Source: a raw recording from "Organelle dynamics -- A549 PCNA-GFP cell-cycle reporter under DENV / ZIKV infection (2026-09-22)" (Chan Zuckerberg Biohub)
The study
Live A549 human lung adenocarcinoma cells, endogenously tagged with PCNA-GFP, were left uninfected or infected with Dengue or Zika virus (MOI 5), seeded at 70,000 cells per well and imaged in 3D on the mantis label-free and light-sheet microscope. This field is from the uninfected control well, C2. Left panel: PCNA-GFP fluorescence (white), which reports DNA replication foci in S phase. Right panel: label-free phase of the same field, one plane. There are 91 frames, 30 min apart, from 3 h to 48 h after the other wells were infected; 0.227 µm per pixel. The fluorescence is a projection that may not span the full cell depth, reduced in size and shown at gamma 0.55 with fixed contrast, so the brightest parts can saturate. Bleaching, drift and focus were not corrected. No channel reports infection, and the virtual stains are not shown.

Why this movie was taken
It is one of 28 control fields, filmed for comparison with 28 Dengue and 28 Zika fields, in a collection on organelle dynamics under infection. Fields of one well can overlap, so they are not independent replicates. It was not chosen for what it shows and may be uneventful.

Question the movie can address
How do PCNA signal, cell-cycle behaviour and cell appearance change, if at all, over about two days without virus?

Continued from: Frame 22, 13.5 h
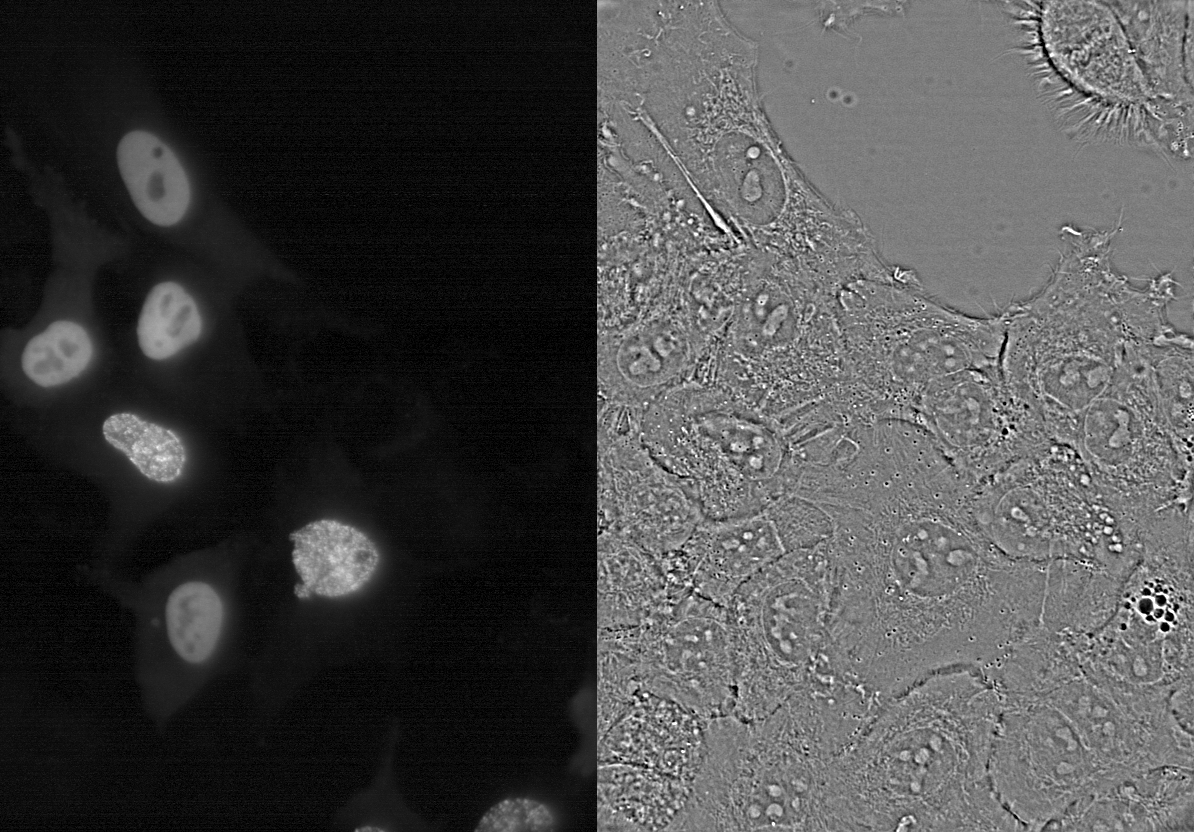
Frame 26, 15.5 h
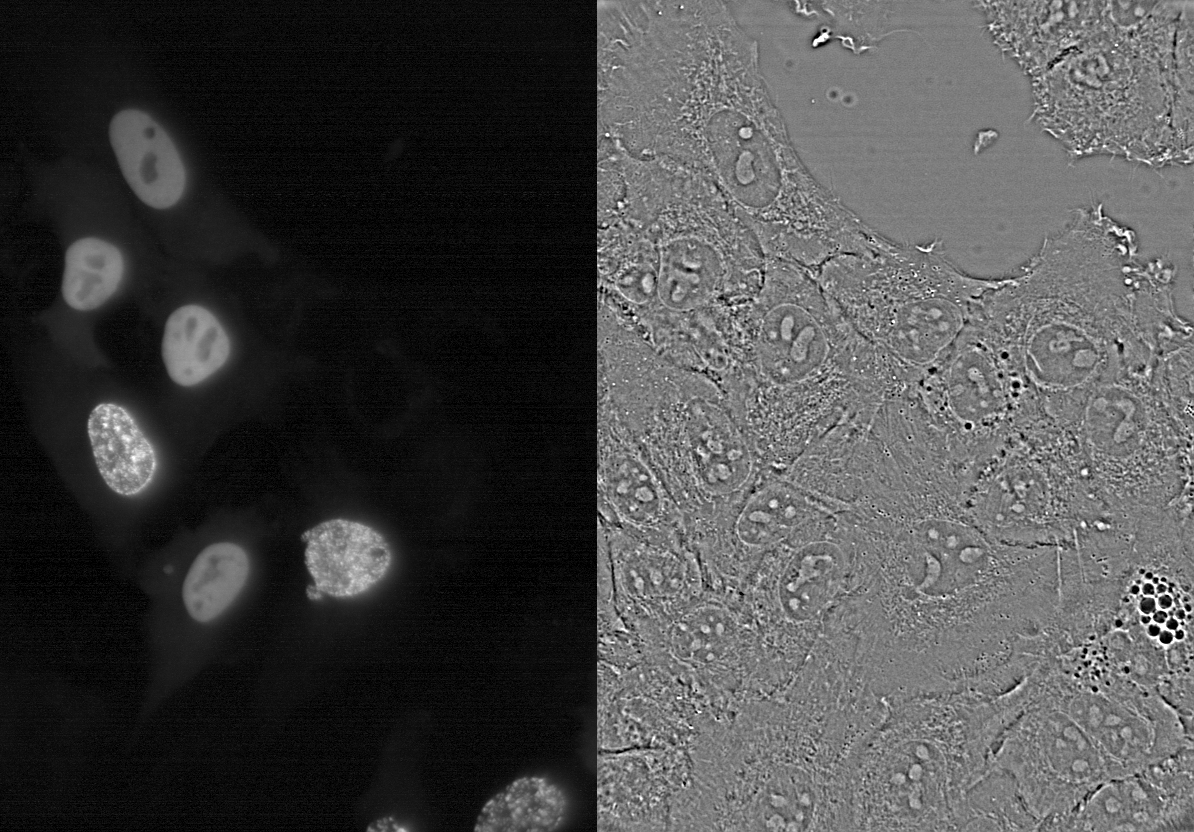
The older S-phase nucleus is moving from mid toward late S. It regains an oval outline by 14.0 h, and from 14.5 h PCNA collects in larger, brighter internal clusters while still lining the rim, probably as later-replicating heterochromatin is copied. Its foci have now lasted about 11 h. The lobed nucleus keeps finer, denser foci after 7 h, and its bud still carries PCNA. The lower-edge nucleus, still replicating after at least 12.5 h, gathers its fine grain into distinct bright foci, so it too is moving toward late S.

Across the gap, the rounded cell respreads into two flattening bodies by 14.0 h, and nucleoli are visible again by 15.5 h, supporting a completed division. At the left margin, where one cell rounded at 13.0 h, two nuclei with nucleoli are now clear, so it divided too.

A smooth nucleus beside the older S-phase one moves away, narrowing at 15.0 h and rounding again, so its cell probably squeezes past neighbours. It is a daughter of the 5.5 h division and still in G1.

Two cells on the right carry dark, vacuole-like bodies. One, which has had a few since about 6.5 h, enlarges them; the other develops a perinuclear ring. Because nucleoli are bright in phase, these bodies are probably fluid-filled endosomes or macropinosomes; vacuolation alone therefore cannot indicate infection.

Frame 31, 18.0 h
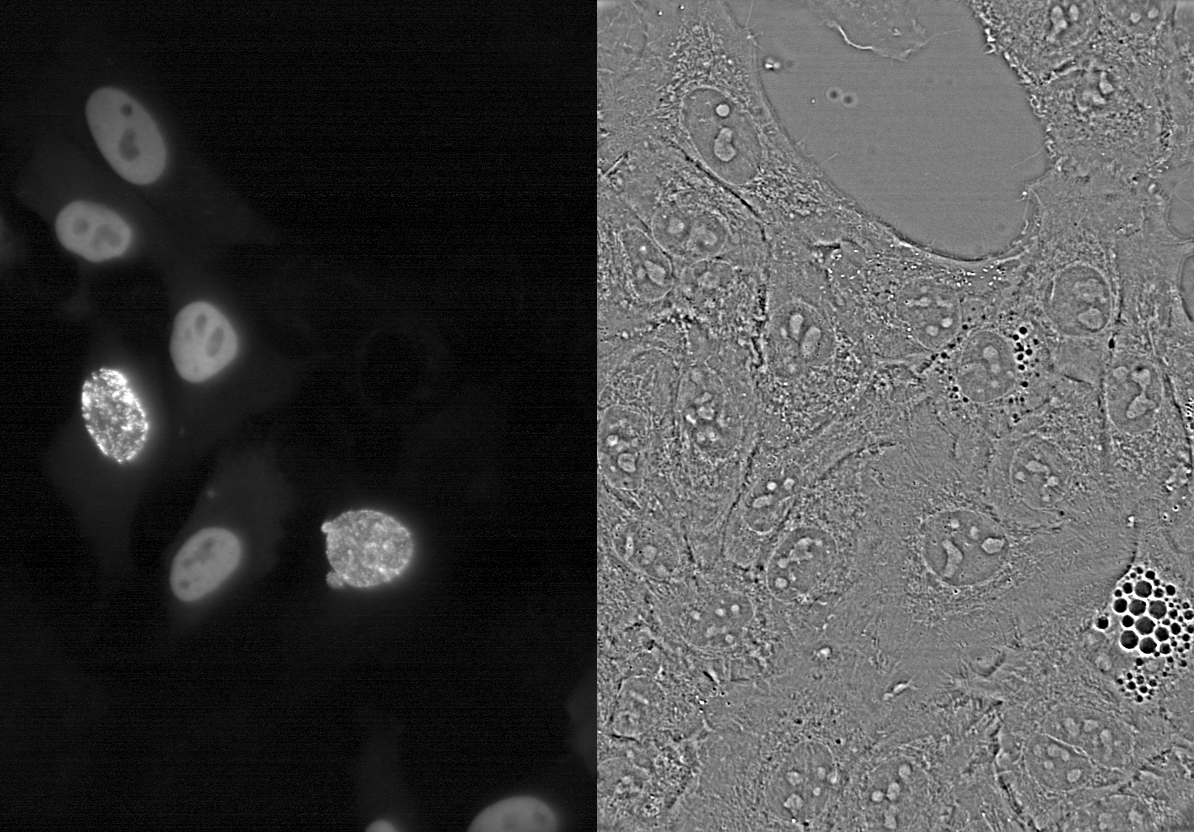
The lower-edge nucleus finishes replication. Its coarse foci become fewer, separate spots by 16.5 h, then a few dots over a smooth pool at 17.0 h, and are gone by 17.5 h. PCNA is being unloaded as the last late-replicating domains finish, so the cell has entered G2. It was already replicating at 3.0 h, so its S phase lasted at least 14 h. The nucleus beside it, cut off by the field edge, loses its foci slightly earlier, so the two may be sisters cycling nearly in step.

The older S-phase nucleus has not reached this point. About 14 h after its foci appeared, they are brighter and clumped at the rim and inside, consistent with late S. The lobed nucleus and its buds keep fine foci.

Cells from opposite sides of the gap meet around 17.0 h and stay joined, closing its right-hand channel and leaving a smooth-edged hole. The vacuolated cell's compartments enlarge and multiply, probably by fluid uptake and fusion, while it stays attached.

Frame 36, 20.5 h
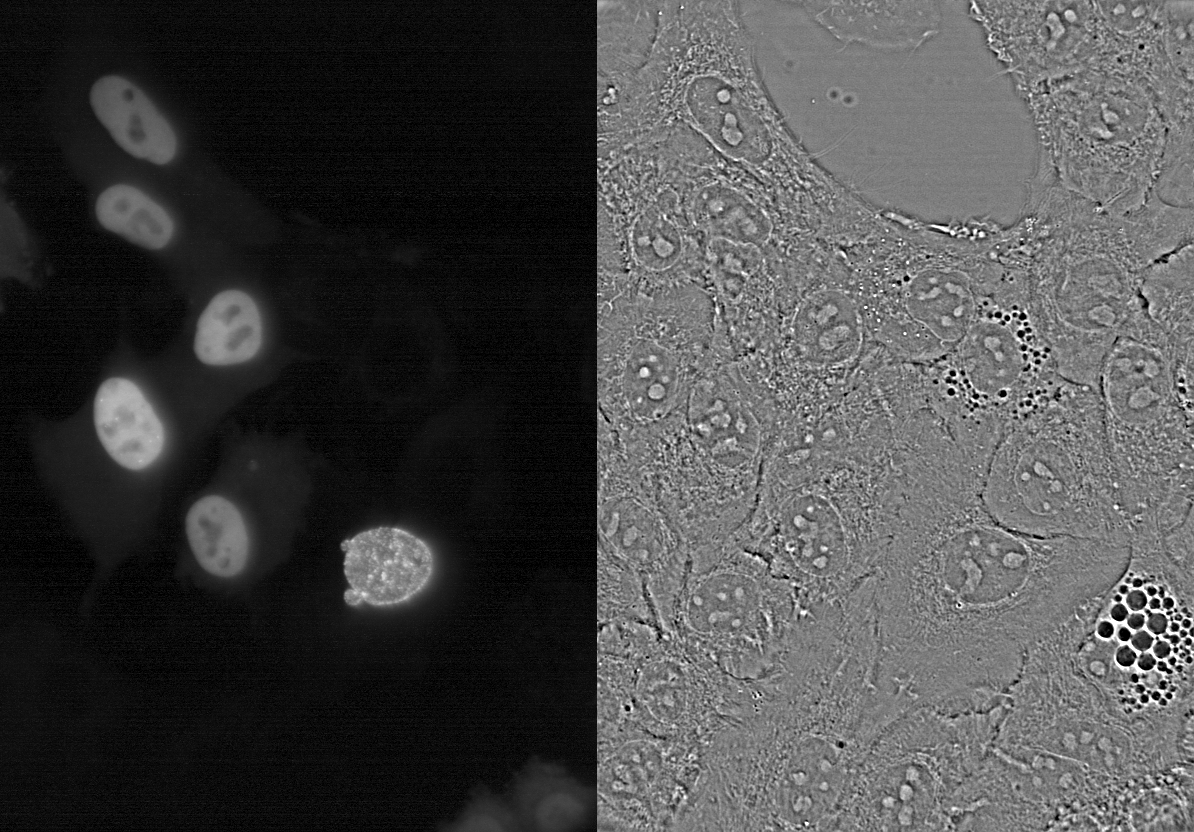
The lower-edge nucleus that finished replicating at 17.5 h divides. At 18.5 h its nucleus is still compact and smooth with a nucleolus; by 19.0 h the envelope has opened and PCNA fills a rounded cell. At 19.5 h two blebbing daughters are separated by a cleft, and by 20.0 h both respread around new nuclei that are brighter than their cytoplasm, so import has restarted. G2 lasted only about 1.5 h.

The older S-phase nucleus completes replication and probably enters G2. By 19.0 h its PCNA sits in fewer, larger clusters. At 19.5 h only small dots remain, mostly near the rim, over a bright smooth pool, and by 20.0 h only a few tiny rim dots are left. The quick brightening of the nucleoplasm suggests clamps unloaded from chromatin rejoin the soluble pool. Its foci lasted about 15.5 h, a long S phase.

The lobed nucleus, about 12 h into replication, now lines its rim with PCNA more clearly, suggesting a move into mid S. The perinuclear vacuoles multiply, and the gap shrinks slightly.

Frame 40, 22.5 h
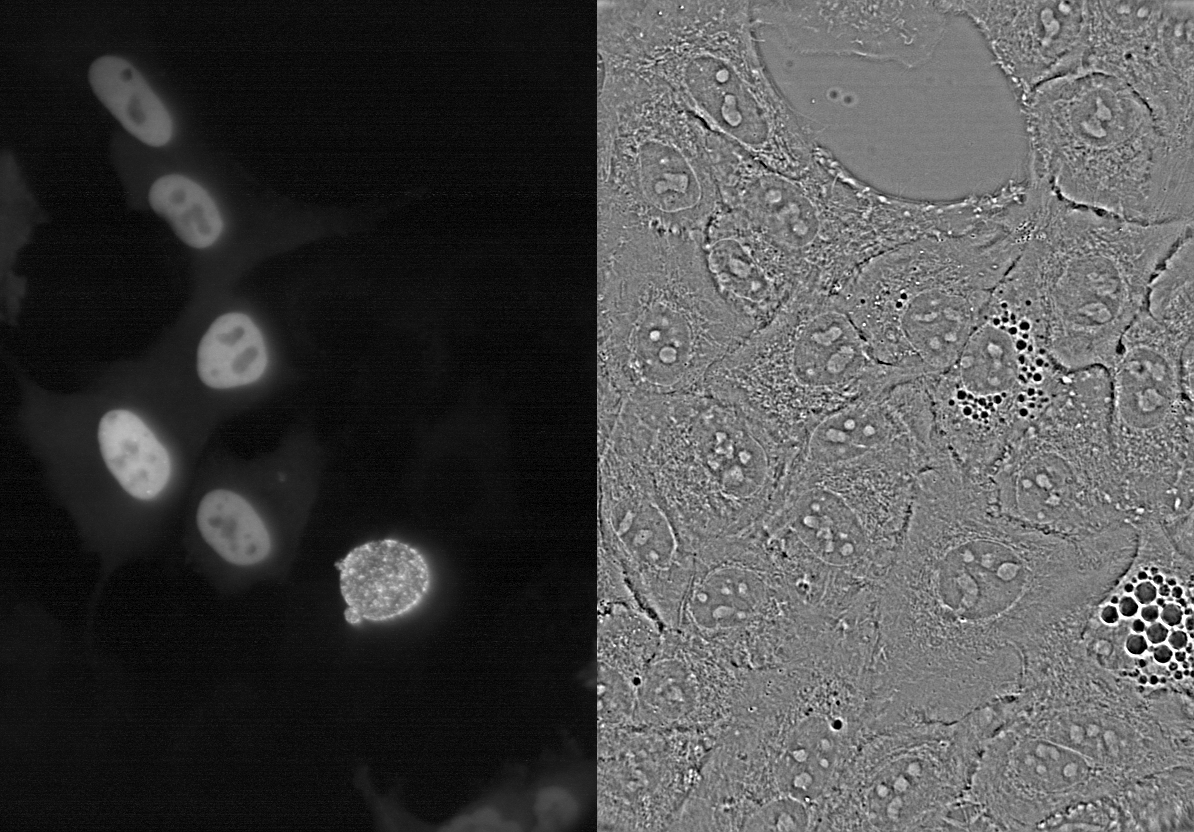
The former S-phase nucleus, the brightest of the left-hand group, has not divided about 2.5 h after its coarse foci disappeared, so it probably remains in G2. A few tiny PCNA dots persist near its rim; they may be last replication sites or repair. The lobed nucleus is still replicating after about 14 h. Its rim stays lined and its internal foci look more discrete by 22.5 h, consistent with mid S, and its buds keep PCNA.

The two lower-edge daughters settle into G1. Both nuclei stay smooth and brighter than the cytoplasm while their cells spread new protrusions, and one nucleus becomes indented, so a normal-looking division can still give an irregular nucleus.

A smooth-nucleus cell below the gap polarises: from 21.5 h it extends a long process along the gap, and its nucleus follows the same way. It is a daughter of the 5.5 h division, migrating rather than replicating. The sheet's lower margin advances too, narrowing the gap. The heavily vacuolated cells remain attached, with no clear further expansion. None of the other smooth nuclei gains replication foci.

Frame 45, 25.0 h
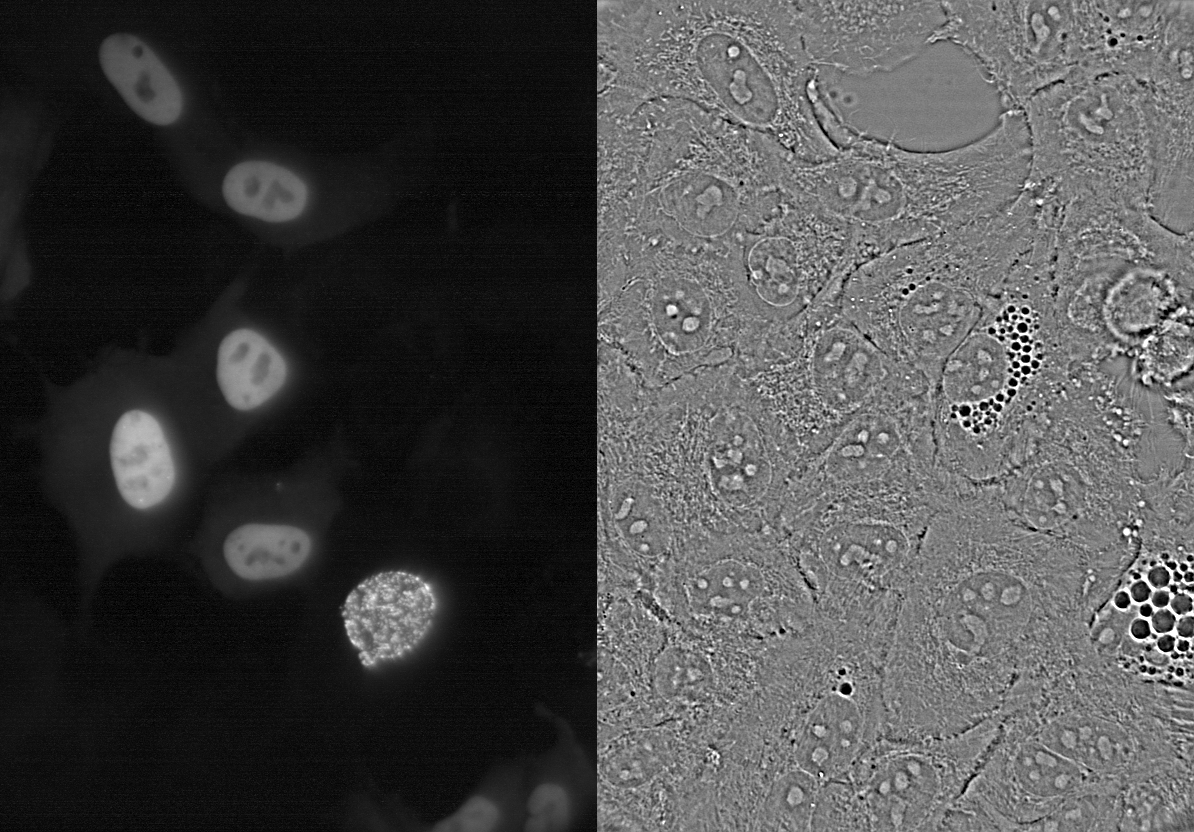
Two PCNA-poor neighbours beside the vacuolated cell divide in succession. The first loses its clear flat outline between 23.0 and 23.5 h, rounds up, separates into two bodies by 24.0 h and respreads by 24.5 h. The second is still elongated at 24.0 h, rounds at 24.5 h and becomes two blebby bodies by 25.0 h. They may be sisters cycling nearly in step, though this could be chance.

The lobed nucleus, about 16.5 h into replication, now carries coarser, more separate PCNA clusters, suggesting a move toward late S; its bud sits closer against its tapering end. The probable G2 nucleus remains undivided 5 h after losing its coarse foci, and still keeps tiny dots. The lower-edge daughters, 5.5 h after separating, stay smooth in G1; both nuclei are bilobed, yet they hold PCNA, so their envelopes still work as barriers.

The sheet closes much of the gap as the polarised cell's nucleus follows its process and the margins advance. The neighbouring vacuoles gather into a crescent on one side of their nucleus, without preventing attachment.

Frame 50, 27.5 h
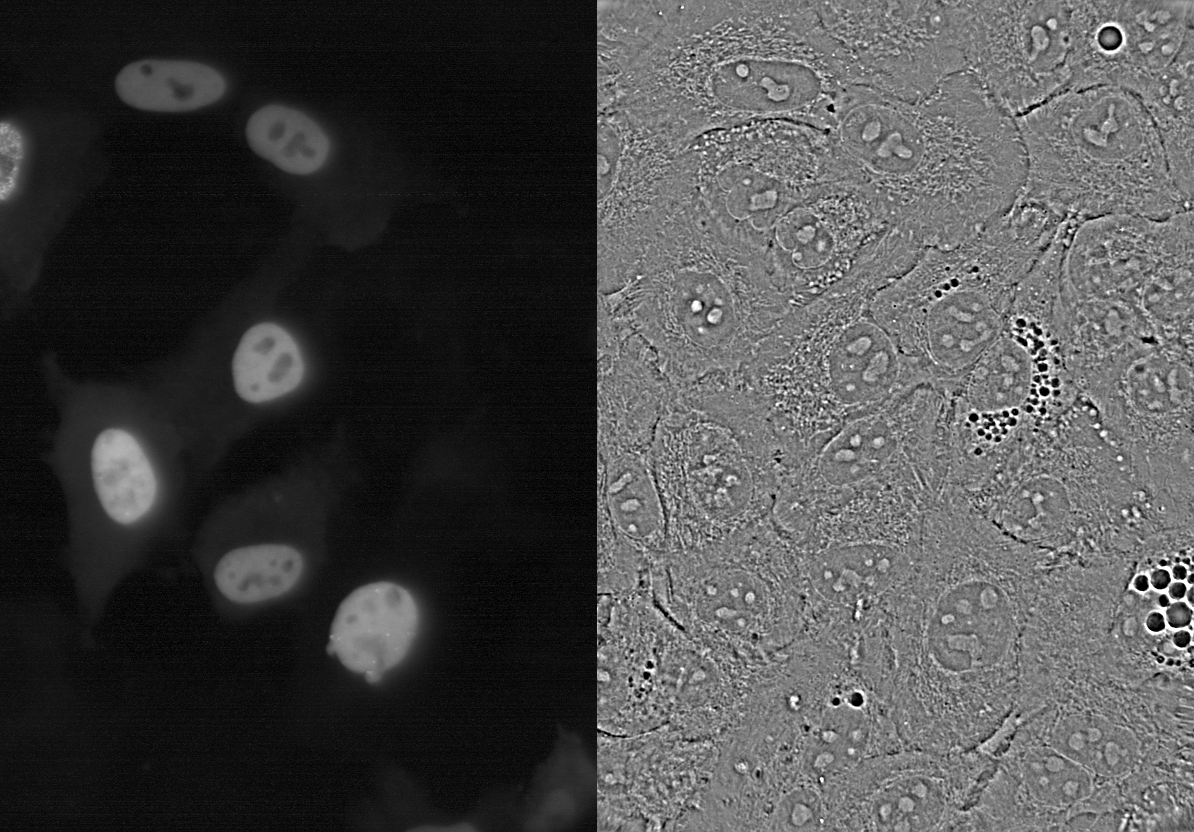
The lobed nucleus finishes replication and probably enters G2. Its PCNA gathers into fewer, brighter clusters by 26.5 h, only scattered spots over a smooth pool remain at 27.0 h, and by 27.5 h the nucleus is nearly smooth with a few tiny dots. This late-S sequence, about 19 h after foci appeared, makes replication much likelier than damage as their main cause. The small bud persists and still holds PCNA. The earlier probable G2 nucleus remains undivided after 7.5 h, so a prolonged G2 or arrest is possible.

A PCNA-positive nucleus entering at the left margin looks smooth at 27.0 h but has bright foci at 27.5 h, suggesting S-phase entry, though it is only partly in view.

Thin lamellae cover the gap by 26.0 h, restoring a continuous sheet. The blebby pair beside the vacuolated cell flattens and regains nucleoli, supporting completed division. At the upper right, small vacuoles give way to one enlarging vacuole, probably by fusion.

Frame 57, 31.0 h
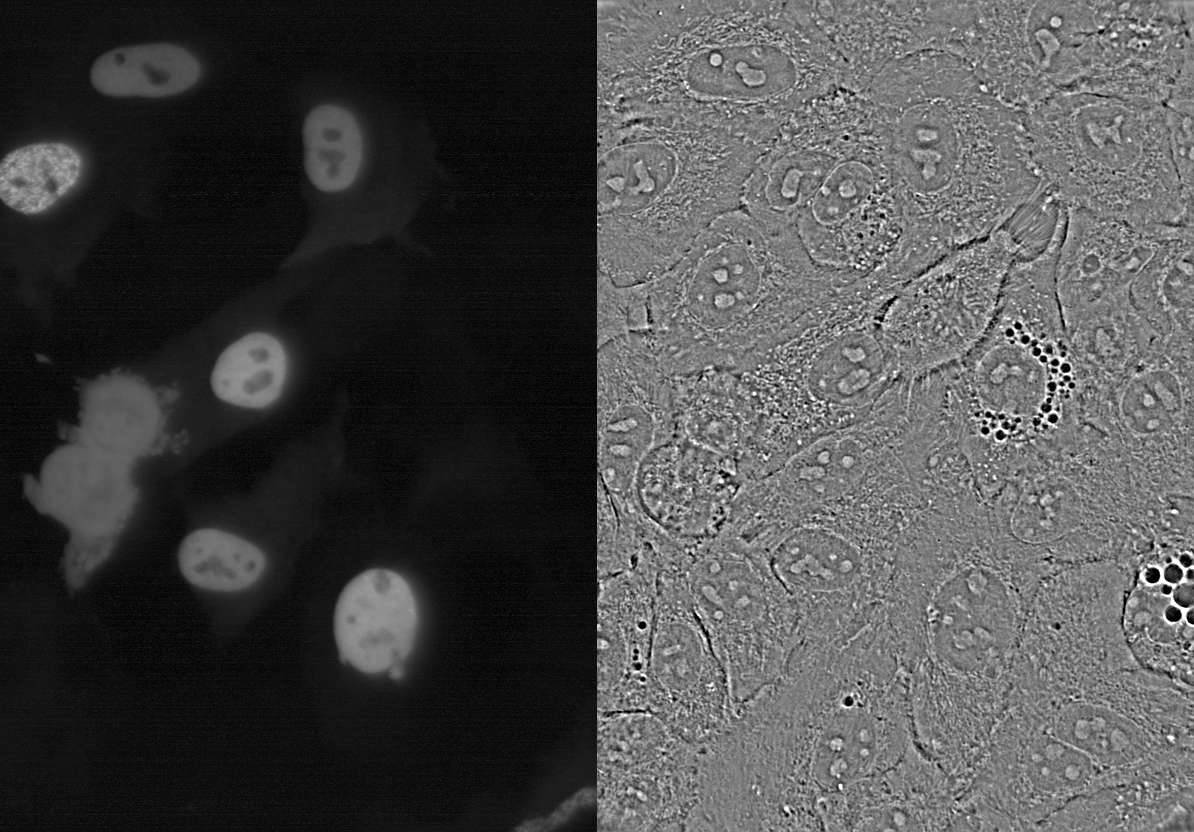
The nucleus that finished replication around 20 h finally divides, so its long G2 was a delay of nearly 10 h, not the permanent arrest I considered. Its nucleus turns and becomes cleft at 28.5 h, perhaps under microtubule forces, as the cell margin retracts. By 30.0 h PCNA fills a round cell except for a dim band, probably the metaphase chromosomes, which exclude it. Two blebbing daughters lie across that band's axis by 30.5 h and are respreading by 31.0 h, with nuclear outlines only beginning to show, so re-import of PCNA is at an early stage.

The left-margin nucleus comes fully into view with dense, fine foci lasting at least 3.5 h, confirming S phase. The right-hand lower-edge daughter also starts replicating: its smooth signal turns grainy at 29.0 h and fills with foci by 30.0 h, about 9.5 h after its birth, so its bilobed shape did not block S-phase entry. The formerly lobed nucleus stays smooth and undivided, still with its PCNA-positive bud.

The large vacuole at the upper right loses its round outline at 28.0 h and shrinks by 28.5 h, as a fluid-filled compartment would when it empties; its cell then rounds on retraction fibres at 29.0 h, probably to divide. Beside the vacuolated cell, a neighbour retracts on fibres by 31.0 h and its nucleoli are lost in grainy texture, probably mitotic entry.

